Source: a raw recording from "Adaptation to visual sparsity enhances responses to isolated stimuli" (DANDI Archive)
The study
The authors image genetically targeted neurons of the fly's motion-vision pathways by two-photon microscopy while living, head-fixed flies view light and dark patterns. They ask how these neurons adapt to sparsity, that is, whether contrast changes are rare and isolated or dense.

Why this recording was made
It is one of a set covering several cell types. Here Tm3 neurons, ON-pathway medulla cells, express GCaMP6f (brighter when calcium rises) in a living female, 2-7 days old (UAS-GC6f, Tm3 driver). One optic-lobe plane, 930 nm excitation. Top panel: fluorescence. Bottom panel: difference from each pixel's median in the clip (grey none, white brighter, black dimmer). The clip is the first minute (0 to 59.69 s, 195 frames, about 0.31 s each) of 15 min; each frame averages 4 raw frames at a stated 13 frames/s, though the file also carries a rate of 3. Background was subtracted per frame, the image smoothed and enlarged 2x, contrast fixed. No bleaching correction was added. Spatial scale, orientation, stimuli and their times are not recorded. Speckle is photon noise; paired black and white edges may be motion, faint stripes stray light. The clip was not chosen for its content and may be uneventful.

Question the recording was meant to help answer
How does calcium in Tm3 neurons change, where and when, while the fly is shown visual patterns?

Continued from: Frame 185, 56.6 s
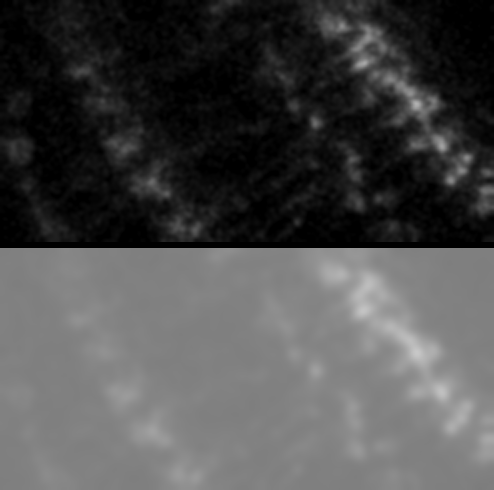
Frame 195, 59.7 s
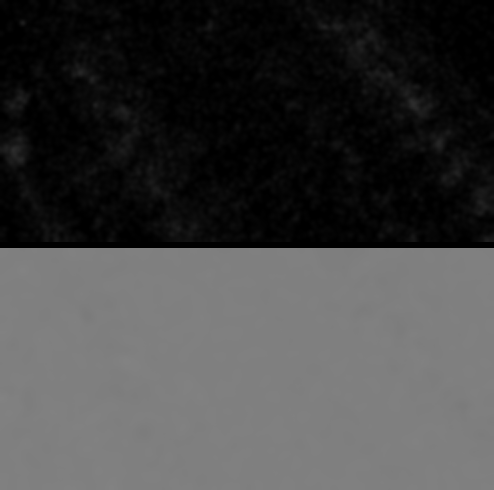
The Tm3 population completes its return to rest and falls silent to the end of the minute. Calcium in the upper-right arbors loses most of its remaining rise by 57.2 s, is faint at 57.5 s and reaches its median by about 58.2 s, with the starting clumps and lower end still dimming together. This smooth, slowing tail suggests that the drive had already stopped, leaving calcium extrusion and GCaMP6f unbinding to set the pace.

The left main band's upper clumps hold most of their small rise to 56.9 s, after the lower ones have lost most of theirs, and near rest only by 57.2–57.5 s. This supports my suggestion that they were recruited last. The leftmost clumps keep their resting fluorescence, so the silence is unlikely to reflect lost focus or laser power.

Over the minute, Tm3 repeatedly responded strongly after pauses, and the full-size late responses show that whatever shrank the seven flash responses had worn off or did not apply to these patterns. Light increments acting through L1 are the likely drive, since responses followed stray display light and matched other Tm3 flies in time. Without recorded contrasts, adaptation to sparsity cannot be settled.

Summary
Tm3 neurons repeat column by column across the medulla. From other work, a light increment reduces L1's inhibitory glutamate release, so Tm3 depolarizes and calcium enters [PMC6845231]. In this movie the arbors lay faint and quiet (0.0 s), then fired seven shared calcium transients, about 2.0 s apart, peaking at 4.6, 6.5, 8.6, 10.5, 12.6, 14.8 and 16.6 s. Stray display light accompanied each for about 1 s, so these were almost certainly wide-field flashes. Calcium began to fall while the light was still on, and the mean rise shrank by about half over the series. The cells were then silent until about 25.5 s.

Four separated responses followed, with only weak, gradual stray light. Those starting near 26, 38 and 55 s began in a few columns and spread to others within about 0.6 to 1.5 s, the second after a brief dip at 38.8 s. The one at 47.4–47.7 s rose nearly everywhere together. Calcium returned to its median after each. The upper-right arbors usually rose most, with the finer row, left main band and linking neurites joining, so whole cells were probably active. Two other Tm3 flies responded at closely similar times, so light is the likely drive and spontaneous activity unlikely.

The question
The movie answers partly. It shows where and when Tm3 calcium changes: brief rises in layered arbors and their linking neurites, strongest in the upper-right band. The 47.7 s frame shows this against rest at 0.0, 36.0 and 59.7 s. Dense flashes gave transient, shrinking responses; isolated later patterns gave strong ones, the mean rise at 47.7 s reaching nearly nine tenths of the first flash.

However, contrasts and patterns are unrecorded, and flashes and later patterns evidently differ, so the contrast between dense and rare events is mixed with the kind of stimulus. Saturated arbors also limit amplitudes. Adaptation across repeated flashes is likely; adaptation to sparsity cannot be judged.

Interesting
1. Responses shrank over seven flashes of similar stray light, most in the left band and linking neurites, without loss of resting fluorescence. Adaptation is likelier than bleaching, but slow focus change could contribute. My confidence is moderate. A structural marker in a second channel, unsaturated detection and flashes at several intervals would test it.

2. The order in which columns were recruited differed among the four late responses, from a local start with spread to near synchrony, and other Tm3 flies peaked within about a second or less. A bright edge or bar moving in different directions would do this. The spread is clear, the pattern inferred. A logged stimulus and receptive-field mapping would settle it.

3. The leftmost clumps are probably cell bodies: rounded, once ring-shaped (37.2 s). The lower one responded in the larger events, most at 40.6 s, and cleared calcium about half as fast as the arbors. If so, the left main band is probably a distal layer. My confidence is moderate. A nuclear marker and volumetric imaging would test it.

